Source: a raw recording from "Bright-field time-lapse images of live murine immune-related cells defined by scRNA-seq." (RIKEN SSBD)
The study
Single live mouse cells were filmed in bright field, then isolated by an automated cell picker and profiled by single-cell RNA sequencing, which gave each cell its type. One set covers three cell lines (T cell, leukemia, hematopoietic progenitor), the other primary blood cells. This file belongs to the three-line set, apparently imaged as a mixture (inferred from the file name).

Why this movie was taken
It is one of many recordings in a collection pairing label-free images with sequencing-based cell types; it was not chosen for an event and may be uneventful. It shows one cell assigned to the leukemia line. Nikon Ti2-E inverted microscope, 20x, one focal plane, greyscale; brightness is optical contrast and depends on focus, not a reporter. 30 frames, 1 min apart, 0 to 29 min. Field 32 x 32 µm, enlarged 4x (0.08 µm per pixel as shown), fixed contrast, no frames dropped or averaged. The crop appears to be re-centred on the cell (inferred), so travel cannot be read, and neighbours or debris may shift. Any other cell in view is of unknown type. No treatment is recorded; medium, temperature and substrate are unknown.

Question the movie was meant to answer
No specific question is recorded; what do this cell's shape, outline and internal texture look like over 29 min, and do they change?

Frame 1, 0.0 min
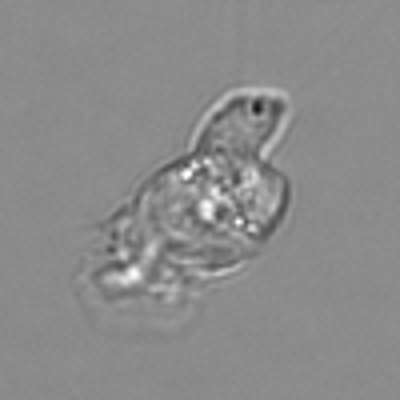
This is a single mouse leukemia cell, a blood-lineage tumour cell whose shape is set by an actin-myosin cortex under the membrane. In motile leukocytes generally, actin polymerisation pushes out lamellae at the front while myosin contraction squeezes the rear into a uropod. Contraction can also drive blebs, where pressurised cytoplasm bulges past a weakened cortex. The recording asks how far such behaviour, and the cell's internal texture, can be read without labels in a cell later typed by its RNA.

The cell is already strongly polarised, stretching roughly 20 µm rather than resting as a sphere. Its main body, about 12 µm wide, carries a cluster of refractile granules, probably vesicles, lysosomes or lipid droplets; the nucleus is likely there too but cannot be outlined. From one end the cell extends a blunt, smooth-sided lobe, narrowed at its base, with few granules except one dense particle near the tip. The opposite end is irregular and folded, fringed by a very faint veil that may be a thin, adherent lamella.

Two very faint lines run from the lobe's tip to the edge of view. They look like the retraction fibres that migrating cells leave in their wake (PMC9786993), so the lobe is probably a trailing uropod and the veil the front. A pseudopod or large bleb, a stressed cell, or a second cell or debris at the ragged end, remains possible.

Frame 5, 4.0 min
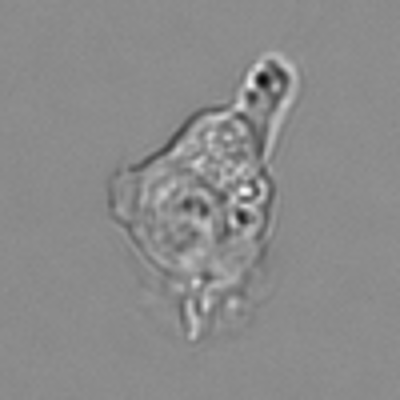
The cell has crawled about 10 µm toward its ragged, veiled end, leaving the lobe end behind it, so the veil is the front and the lobe the rear. Measured against the fixed background texture, almost all of this happens in one burst between 1 and 2 min, a pace close to that of T cells on ICAM-1 (13-17 µm/min, PMC2994845). Just before it, at 1 min, the rear half of the body was thick and refractile, so myosin squeezing from behind may have helped drive the burst. The broad lobe collapses to a small knob within the first minute, is carried along with the body, then draws out into a stalk roughly 3 µm wide that still holds the dense particle. A bleb would usually be reabsorbed, so this persistent, trailing stalk is best read as a uropod.

Internal order supports that. A rounded area with dark spots, probably the nucleus and nucleoli, now sits in the wider body, and the granules have gathered between it and the stalk; in migrating T cells the centrosome likewise lies behind the nucleus (PMC2808253). The front rebuilds its folds and veil every minute, and a thin flap has spread from one flank, consistent with actin-driven ruffling. The body also briefly forms a waist, suggesting contraction. From 2 to 4 min it changes shape with little further travel.

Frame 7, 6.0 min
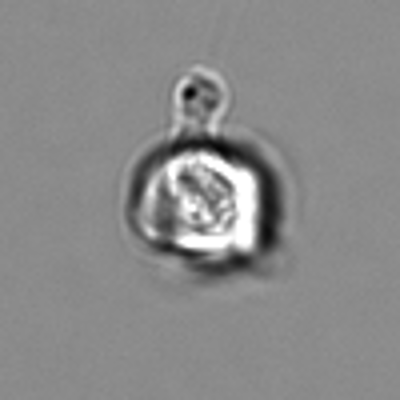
The cell pulls its rear in, then withdraws its spread front and rounds up into a thicker, taller body, probably as myosin tightens the cortex and adhesions let go. Between 4 and 5 min the tail slides about 7 µm forward over the substrate while the front gains only about 4 µm, leaving the body domed with its front gathered into upright folds. By 6 min the flank flap and most of the veil are gone, the front has drawn back about 3 µm, and total length has dropped from roughly 23 to 16 µm, so more of the shortening comes from the rear catching up than from the front. The body now refracts light strongly, as a thick cell does. A focus shift alone is unlikely, since the stalk stays sharp and low in contrast.

From 5 to 6 min the knob, still holding its dense particle, stays put while the body shifts about 6 µm sideways around it. The stalk shortens to a thin neck but is not absorbed, so the cell keeps its polarity. Very faint streaks beyond its tip could be retraction fibres, which would fit a uropod still attached to the substrate.

Refraction now hides the nucleus and granules. Such rounding could be a pause in a crawling cycle, detachment or early stress; respreading would favour the first.

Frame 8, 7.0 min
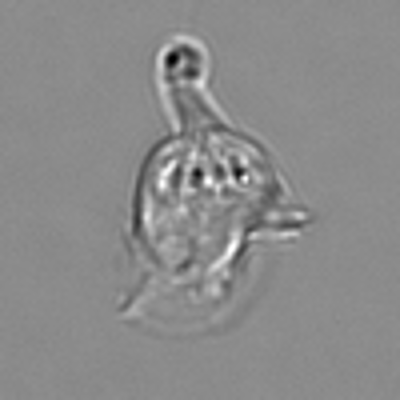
The cell respreads within one minute, so the rounding was a brief pause in a crawling-type cycle rather than lasting detachment or early death. Its body flattens enough to lose the strong refraction, and overall length returns from about 16 to 24 µm. At the end opposite the stalk it pushes out a thin, smooth-edged fan about 5 µm deep, a rate plausible for an actin-driven lamella in a fast leukocyte. The fan's pointed corner and the stiff ridge on the other flank are probably membrane folds or upright ruffles, though either could be an adhesion point under tension.

The stalk lengthens and its base widens into the body, while the knob keeps its dense particle. Against the fixed background texture the knob moves less than 1 µm while the front advances about 6 µm, so the cell lengthens by protrusion ahead of an anchored uropod. Granules reappear in a row between the stalk and a smoother region that is probably the nucleus, so front-to-rear order survived the contraction.

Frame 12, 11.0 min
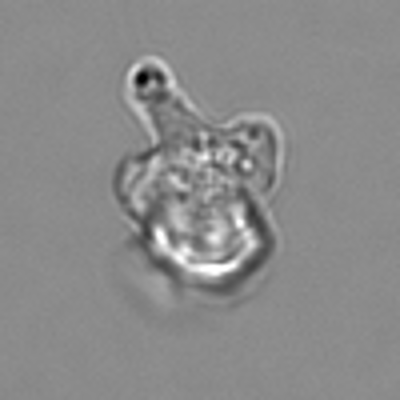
The cell keeps its rear but repeatedly changes where its front lies, and so begins to turn. At 8 min the body splits into a smooth, refractile lobe and a granule-filled flank lobe about 10 µm across with a ruffled edge. By 9 min both have merged into one elongated body, arguing against a second cell or division. This looks like competing actin-driven protrusions, with the smooth lobe perhaps holding the nucleus. The flank lobe's side prevails: by 10 min the body has shifted about 7 µm that way while the tail's knob moved only about 2 µm.

A blurred, ruffled front at 9 min, probably lifted off the substrate, gives way by 10 min to a flat body and thin lamella. At 11 min the front gathers into a thick, refractile rim with lobes on both flanks, probably as myosin contraction outpaces adhesion, and the knob slides about 3 µm after the body. This resembles the 6 min rounding, but two episodes do not establish a rhythm.

The stalk and its dense particle persist, supporting a stable uropod. Granules, however, enter the flank lobe and front before regrouping near the stalk, so the internal order I described earlier is less fixed than I suggested.

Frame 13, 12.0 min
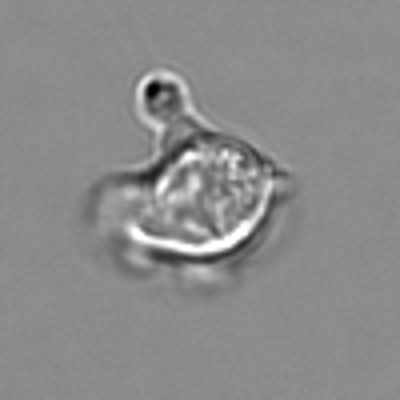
The cell completes the contraction that began at 11 min, drawing its spread parts into a compact, domed body, probably because myosin tightens the cortex while adhesions let go. Total length falls from roughly 20 to 16 µm, and the thick refractile rim now runs almost continuously around the front and one flank. The granule-filled flank lobe is withdrawn to a small pointed remnant, perhaps a last adhesion or a fold. Its granules probably returned with it, since fine granules now crowd that side of the body.

Retraction is not uniform: the opposite flank now carries a blurred lobe extending about 5 µm, with more blurred bulges beyond the front. While the knob stays sharp, these are probably ruffles or blebs raised off the substrate, where protrusion continues without attachment.

The stalk shortens to a thin-necked knob and keeps its dense particle, as at 6 min, so the uropod-like rear again outlasts front collapse. The knob is not fixed, however: it slides nearly 3 µm over the substrate, continuing its slip of the minute before, while the body's centre shifts less than 2 µm. The rear has probably let go in part and is being drawn after the body. Whether the cell respreads is still open.

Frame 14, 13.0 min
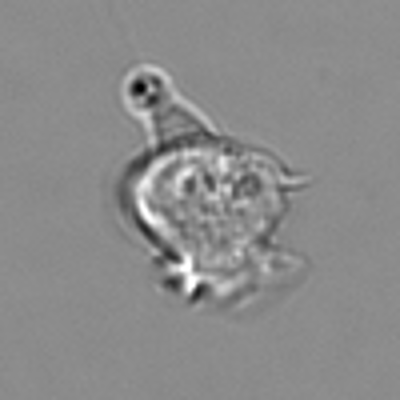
The cell starts to respread, so this second rounding, like the one at 6 min, was reversible. The thick refractile rim disappears from most of the front and from the former granule-filled flank, as expected if the body flattens there. A thin, faint lamella about 4 µm deep now extends from that side of the front, probably by actin polymerisation on renewed adhesion. Beside it, a highly refractile knot is probably a bunched fold or upright ruffle.

The opposite flank does the reverse: its blurred lobe is withdrawn within the minute, leaving a smooth, thick edge. A bleb or an unattached ruffle could both be lost that fast. The small pointed remnant has become a spike about 2.5 µm long, perhaps a retraction fibre or filopodium.

The stalk lengthens on a broad triangular base and keeps its dense particle, consistent with a tethered uropod under tension. Dark spots reappear in the body on the stalk side, possibly nucleoli, though vesicles would look similar.

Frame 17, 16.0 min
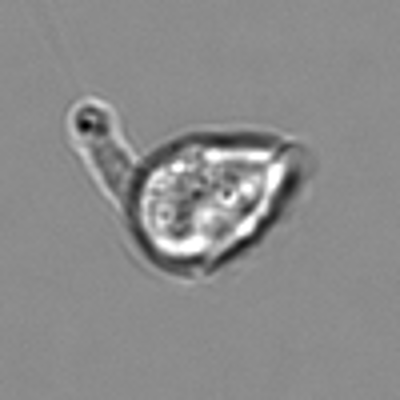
The cell runs through another spread-and-contract cycle. At 14 min it again splits into a smooth lobe and a granule-rich flank lobe, each 8-10 µm across, joined by a waist; by 15 min they merge and a thin, faint lamella fans from the granule-rich side. As at 8-9 min, this fits competing protrusions in one cell, not division. By 16 min the lamella is almost gone and the body is domed behind a thick refractile rim, probably because myosin contraction again overcomes adhesion. This third rounding makes recurrence more likely, though one-minute sampling cannot fix a period.

This time the stalk stays about 8 µm long instead of shortening, and the body sits at an angle to it. The front has probably turned while the uropod stays tethered; faint streaks beyond its tip through all these frames support retraction fibres. The straight front edge between two corners suggests cortex under tension between adhesions. Some dark spots now have bright halos, favouring vesicles over the nucleoli I suggested.

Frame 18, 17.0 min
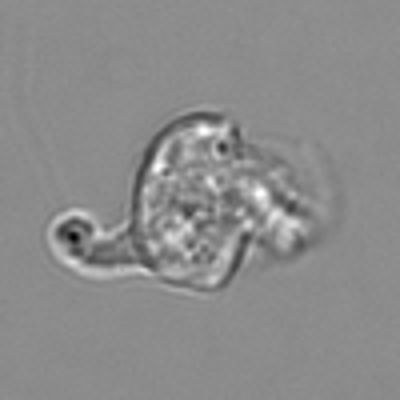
The cell respreads within a minute and swings its body about 7 µm around its tail, so its third rounding, like those at 6 and 12 min, was a reversible contraction. The thick refractile rim thins around most of the body as it flattens to about 14 µm across. From the front the cell pushes a blurred, ruffled lobe, probably raised off the substrate, inside a very faint arc-edged veil. The veil is probably an actin-driven lamella spreading a few micrometres beyond the lobe. The rear side stays smooth, so protrusion remains polarised.

Against the fixed background texture the knob, still holding its dense particle, moves less than 1 µm; it is the body that travels, turning the tail-to-body axis by about 45° and bending the stalk into a hook. A faint fibre runs straight from the knob for about 11 µm, then bends sharply, and keeps the direction it had a minute earlier. The knob's attachment has therefore not let go, and the bend may mark where the fibre sticks to the substrate. The hooked stalk itself is probably slack or flexible.

Granules spread through the body, with several dark spots on the flank nearest the stalk and one haloed particle, probably a vesicle, by the front corner. No nucleus can be outlined.

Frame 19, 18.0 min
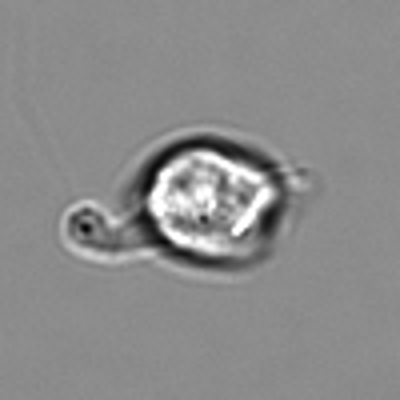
The cell contracts again only a minute after respreading, probably because its new front never gained firm adhesion and myosin tension pulled it back. The ruffled lobe and its thin veil are withdrawn almost completely, leaving a blurred tag about 2 µm long beyond the front corner, perhaps a last fold or a retraction fibre. The body shrinks from about 14 to 11 µm across and regains a thick refractile rim, as expected if it domes up. A straight, highly refractile bar about 4 µm long behind the front edge is probably a fold or steep face of the contracted cortex.

This fourth rounding follows the third by two minutes, against four to six minutes between earlier ones. Spreading may be getting less stable, but one interval cannot show a trend.

The tail stays about as long and remains hooked with its dense particle, so this contraction neither absorbs nor straightens it. A thin web at its base may be membrane left as the body drew in. Refraction again hides the nucleus.

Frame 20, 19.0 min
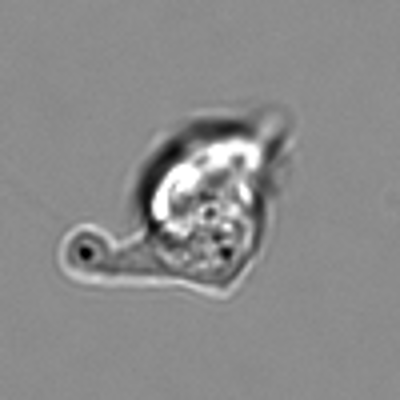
The cell respreads on one side only, so its fourth contraction also reverses within a minute, but incompletely, and it pulls its tail along. The flank continuous with the tail flattens: its refractile rim disappears and granules come back into view, as expected if that side adheres and thins. The opposite flank keeps a thick refractile crescent and is probably still domed and contracted. The body lengthens from about 11 to 14 µm, now at a steep angle to the tail.

After moving less than 1 µm in each minute since 12 min, the knob slides about 4 µm over the substrate while the body advances about 5 µm. The rear adhesion has probably yielded to the pull of the body. The tail loses its hook and gains a broad triangular base, its outer edge running almost straight for about 11 µm from the knob to a new pointed corner of the body, as expected of cortex stretched by that pull. The faint fibre beyond the knob swings round too, yet still points back to the bend seen at 17 min, so its far end probably remains attached. The dense particle stays in the knob.

A blurred projection about 3 µm long beside the domed end is probably an unattached ruffle or fold. A haloed spot and a dense particle in the flattened part are probably vesicles; the nucleus still cannot be outlined.

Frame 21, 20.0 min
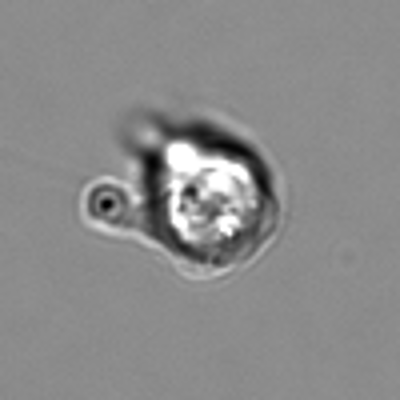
The cell contracts a fifth time, pulling in both its tail and the flank that had just spread, probably because myosin tension again overcomes their adhesions. That flank loses its pointed corner and domes up, so refraction now surrounds almost the whole body, which is about 11-12 µm across. Only thin crescents of margin remain flat on the sides next to and opposite the tail, perhaps residual lamella. As the 19 min spreading was one-sided, 18-20 min may be one long contracted phase rather than two full cycles.

The blurred projection beside the domed end is gone, and another about 3 µm long appears on the tail side, next to a very refractile bulge. A new unattached ruffle or bleb is likely, though rotation of the body could have carried the old one round.

The tail shortens to a round knob on a short neck, keeping its dense particle. It shortens because the knob slides another 4 µm or so over the substrate while the body's centre moves only about 1 µm: the rear catches up, as in the retraction step of a crawling cycle. Its stretched edge is shorter and curved, so tension has probably eased. The dense particle near the lost corner can no longer be followed, and the nucleus stays hidden.

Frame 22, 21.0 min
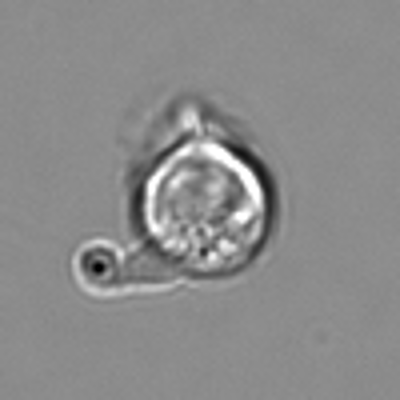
The cell only partly relaxes from its contraction: it loses much of its strong refraction, as a lower body would, but stays rounded, 11-12 µm across, inside a thinner refractile rim. The highly refractile bulge is gone. The body now tapers to a point away from the tail, topped by a blurred, folded projection about 3-4 µm long with very faint veils on either side, probably ruffles and thin lamella starting a new front.

Granules and dark spots gather on the tail side of a smoother round area about 6 µm wide, probably the nucleus, so the front-to-rear order weakened at 11 min has returned.

The tail lengthens on a broad web with a straight outer edge, suggesting renewed tension. Against the fixed background texture the body moves about 4 µm toward the new front and the knob less than 1 µm, as expected for a uropod that drags behind. A dark speck nearby is no reference, because it drifts about 2 µm over the same minute.

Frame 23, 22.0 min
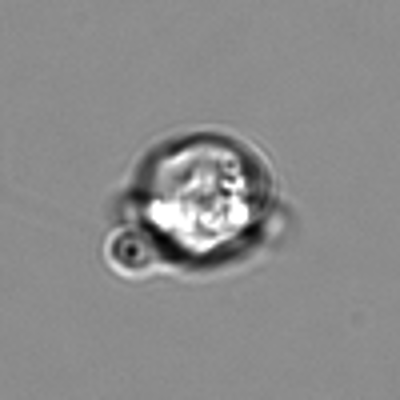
The cell contracts again before its new front has spread, and the contraction probably draws the body back toward its anchored tail. The folded projection and faint veils at the front are gone. The body stays 11-12 µm across but becomes strongly refractile, especially on the tail side, as expected if it domes up. The cell has not spread fully since 18 min, so this is probably one prolonged contracted phase.

The tail's straight-edged web collapses to a short neck, and its knob keeps the dense particle. Measured against the same faint speck, the knob barely moves while the body shifts about 3 µm toward it, undoing part of the 21 min advance. Their matching positions make a drifting speck less likely and support a tethered uropod.

Small blurred projections on both flanks are probably unattached ruffles or blebs, so protrusion has lost its single direction. Dark spots now line the flank away from the knob, so the front-to-rear order seen at 21 min is again unclear, though refraction hides much of the interior.

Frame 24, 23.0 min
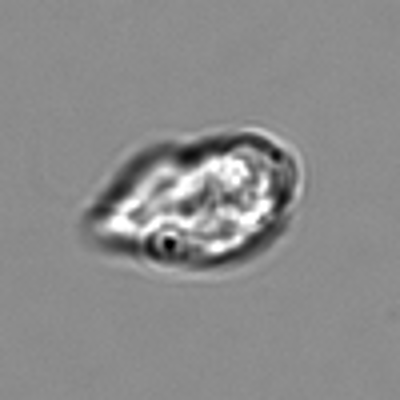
The cell breaks its round, contracted state by pushing a thick lobe out on the tail side, past its anchored tail, so its polarity may be reversing. The body lengthens from about 12 to 17 µm and tapers to a point roughly where the small projection beside the tail was. It stays strongly refractile inside a thick rim, so this is probably cytoplasm driven into a new protrusion by cortical contraction rather than a flat, adherent lamella.

Measured against the same faint speck, the tail's dense particle hardly moves. The far end of the body also stays nearly in place, while the tail-side end advances about 5–7 µm. The tail therefore seems to be engulfed where it is anchored: its neck vanishes and the particle now sits at the body margin. Part of the knob's outline remains, so it may be overlapped rather than absorbed.

This weakens my view of the tail as a permanent rear. Internal texture is scattered, and no nucleus can be outlined.

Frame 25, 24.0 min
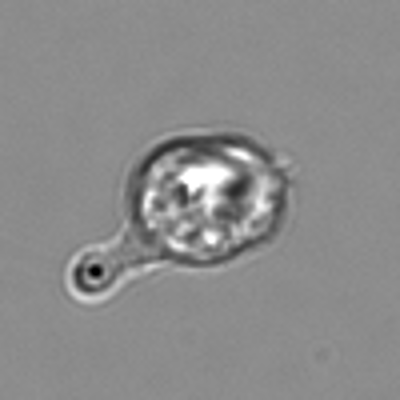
The cell abandons the tail-side lobe within a minute and draws its tail out again, so the reversal of polarity I suggested at 23 min did not hold. Cortical contraction probably pulled the lobe back before it could adhere, and its cytoplasm returned to a rounded body about 11-13 µm across. The refractile rim thins, consistent with partial relaxation, but the body has not flattened and no broad lamella is visible.

The tail reappears as an intact knob holding the dense particle on a broad, tapering web, which means the lobe overlapped it rather than absorbing it. Judged by what appears to be the same faint speck, the knob moved only about 1 µm, while the far end of the body advanced about 5 µm away from it. That again fits a tethered uropod stretched by the body, though the speck's identity is less certain this time.

A faint tag about 2 µm long at the far end may be a small ruffle or retraction fibre. Granules and dark patches remain scattered, hiding the nucleus.

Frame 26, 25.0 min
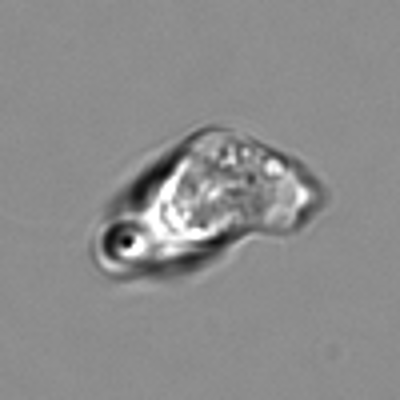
The cell ends its long rounded phase by flattening the body while the tail-side end stays thick, so its polarised shape returns. Away from the tail, strong refraction fades and fine granules come back into view, as expected if the body spreads and thins. The advancing end becomes blunt and angular, with a smoother, granule-poor zone behind a still refractile tip, perhaps an actin-rich front; no broad lamella is visible.

The tail's narrow neck widens into a wedge bounded by thick, blurred ridges, probably cortex folded or raised by myosin contraction. Its knob stays distinct and keeps the dense particle.

The cell changes shape almost in place. Against the fixed background texture the body's centre moves about 1 µm, the far end gains less than 1 µm, and the knob slips about 1.5 µm, mostly sideways; total length stays near 19-20 µm. Flattening here therefore brings little forward travel, and the rear holds or creeps rather than following a moving front. The nucleus still cannot be outlined.

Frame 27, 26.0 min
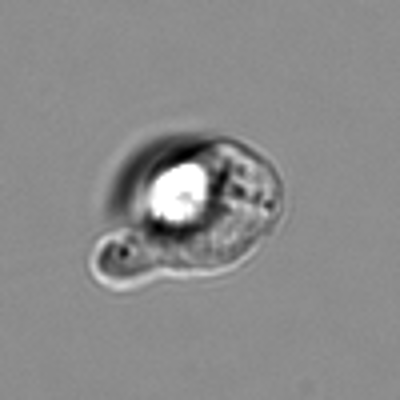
The cell contracts again, but only on one flank, so the spreading at 25 min did not end its contracted phase as I had said. Overall length falls from about 19 to 16 µm while one side heaps into a very refractile dome, probably because myosin tightens the cortex and cytoplasm collects there. The dome's outer edge is blurred while the rest of the cell stays sharp, so it probably rises well above the substrate. The nucleus could lie inside it, but that is a guess.

The opposite flank flattens into a smooth-edged sheet with visible granules, continuous with the tail. The tail loses its thick ridges and much of its refraction, as expected if it thins, and keeps the dense particle on a broader neck. The angular front recedes about 2 µm into a rounded margin without a lamella, and dark spots, probably vesicles, line up toward it.

Against the fixed background texture the whole cell shifts about 3 µm toward the domed flank, the knob moving almost as far as the body. The dome therefore lies on the side the cell is moving to, and may be a thick new protrusion as well as a contracted heap; the rear now slides with the body instead of holding.

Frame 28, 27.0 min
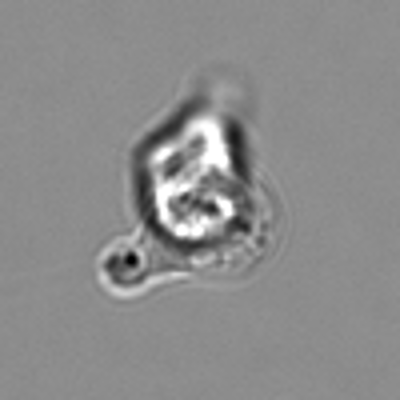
The cell redirects its advance within a minute, turning the tall dome into an upright, faceted body about 9 µm wide and 12 µm long that now points at a steep angle to the tail. The dome's uniform glare breaks into refractile ridges around darker, granule-like patches, as expected if the cortex folds while cytoplasm flows from the dome into a new protrusion. Beyond the far end the cell raises a blurred projection about 3-4 µm long, probably an unattached ruffle or bleb. Its outer end lies about 5 µm beyond the previous outline.

The sheet on the opposite flank is not withdrawn: a very thin, faint-edged margin with a few granules lies there, 2-3 µm further out than the sheet's edge a minute earlier. Fresh lamellar spreading is therefore likelier than a passive remnant, although some of the sheet's cytoplasm may have drained into the body.

The tail narrows to a round knob holding the dense particle, joined by a thin web and a fine strand. Against the fixed background texture the knob slides about 3 µm and the body nearly 4 µm the same way, so this tail is being dragged along under mild stretch rather than held in place. The nucleus remains unresolved.

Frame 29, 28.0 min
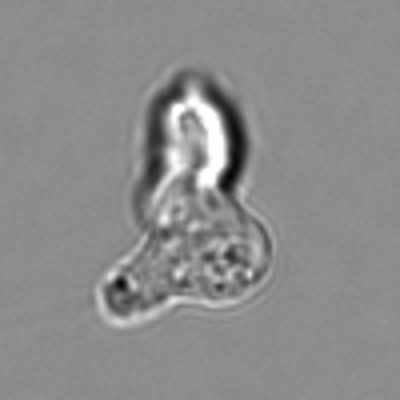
The cell drives a thick lobe forward while flattening its rear half, so the body splits into two zones as it did at 8 and 14 min. Next to the tail, the refractile ridges give way to a flat, granule-filled region about 10 µm across, as expected if the cortex slackens and adhesion returns. The opposite half becomes a tall, smooth lobe about 8 µm wide and 10 µm long with a thick refractile rim and few visible granules. Its tip reaches about 4 µm beyond the end of the earlier blurred projection, which it has overtaken or absorbed, so this half is protruding and not simply staying contracted. It probably holds much of the displaced cytoplasm, and perhaps the nucleus, pushed out by contraction behind.

The thin flank margin thickens, fills with dark spots, probably vesicles, and lies about 2 µm further out, as expected of a lamella into which cytoplasm flows.

The tail's web and fine strand broaden into a neck about as wide as the knob, continuous with the flat region. The dense particle remains in place. Cytoplasm has probably flowed back into the uropod, even as its knob slides about 2 µm after a body that moves between 3 and 4 µm.

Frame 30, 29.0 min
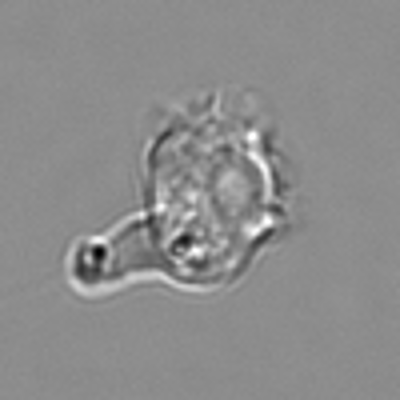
The cell withdraws its tall lobe and flattens almost everywhere, probably because cortical tension drops and adhesion returns. The lobe loses nearly all its strong refraction, its tip draws back about 4 µm, and it merges with the granular rear into one body about 10 by 13 µm, so the two zones at 28 min were again one cell redistributing its cytoplasm. Blurred folds and a faint veil about 2-3 µm deep now fringe the front and far flank, probably new ruffles and lamella. That flank has advanced about 5 µm, so the cell is turning toward it. Part of it stays thick, with a refractile edge ending in a pointed corner, perhaps an adhesion or fold.

The tail narrows again into a smooth, granule-poor web while its knob keeps the dense particle and slides about 2 µm after the body, so any backflow into the uropod was short-lived. Dark, haloed particles gather near the tail's base. A smooth oval about 3 by 4 µm may be part of the nucleus, though it is small for a whole one, and a vacuole is possible.

Over 29 min the cell changes shape every few minutes yet keeps its tail, and its body ends about 30 µm from where it began. This supports a live, migrating cell.

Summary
This leukemia cell crawls, changing its front repeatedly while keeping its tail. Measured against the fixed background texture, its body ends about 30 µm from its start after a curved path. In other leukocytes, actin drives protrusion and myosin drives contraction; both are inferred here. At 0 min the cell is elongated, with a blunt trailing lobe that narrows by 4 min into a stalk and knob holding a dense particle. The body rounds and turns strongly refractile at 6, 12 and 16 min, respreading within about a minute each time. It forms two lobes at 8 and 14 min, then merges. From 18 to 28 min part or all of it stays thick and refractile, with a one-sided respread at 19 min, partial relaxation at 21 and 24 min, a brief lobe over the tail at 23 min and partial flattening at 25 min; by 29 min it is mostly flat again with ruffled edges. The tail is probably a uropod. It holds still for minutes, then slides in steps, and a faint fibre trails from it.

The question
The movie answers clearly that shape and outline change, often within one minute. The cell alternates between a flat body with folds or a faint veil (0, 7, 29 min) and a domed, refractile one (6, 12, 16, 18 min); 19 min shows both states at once. The knobbed tail with its dense particle is the most constant feature (12, 19, 24, 29 min).

Texture is answered only partly. Granules redistribute, but doming hides the interior, so lost detail need not mean changed contents. A smooth oval at 29 min could be part of the nucleus or a vacuole. Molecular causes remain unanswered. So does typicality: of three other recordings of this line, one trails a similar knob and fibres, one polarises without a knob and one stays mostly round.

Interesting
1. From about 12 min the tail's fibre keeps pointing back to within about 2 µm of one spot, while it turns by roughly 80°. The knob stays about 9-13 µm from that spot from 5 to 26 min, then pulls away to about 19 µm, and the tail-to-body axis turns about 140° between 0 and 19 min. The fibre may be a retraction fibre stuck to the substrate that bends the cell's path into an arc until it yields. The geometry is fairly certain; the restraint is a guess. T cells that cannot release rear LFA-1 adhesions trail thin extensions that hold them back (PMC2994845). Cutting the fibre by laser, with integrin labelling, would test it.

2. The dense particle stays in the knob through every contraction and the 23 min overlap. It could be a lysosome, since lysosomes move to the uropod of migrating dendritic cells (PMC8184920), a lipid droplet, or debris trapped or stuck outside. Retention is clear, identity unknown. Lysosome, lipid and membrane dyes in confocal stacks would distinguish these.

3. The rear advances in steps: about 9 µm at 1-2 min, 7 µm at 4-5 min, 6 µm at 10-12 min and 9 µm at 18-20 min, then 1.5-3 µm each minute after 24 min. Several steps accompany rounding, but the knob hardly moves in the contractions at 16 and 18 min, so contraction alone does not release it. Contraction may need weakened rear adhesion to do so. The steps are clear, the cause and any period are not. Faster imaging with myosin and adhesion reporters, mild myosin inhibition and varied coatings would separate them.

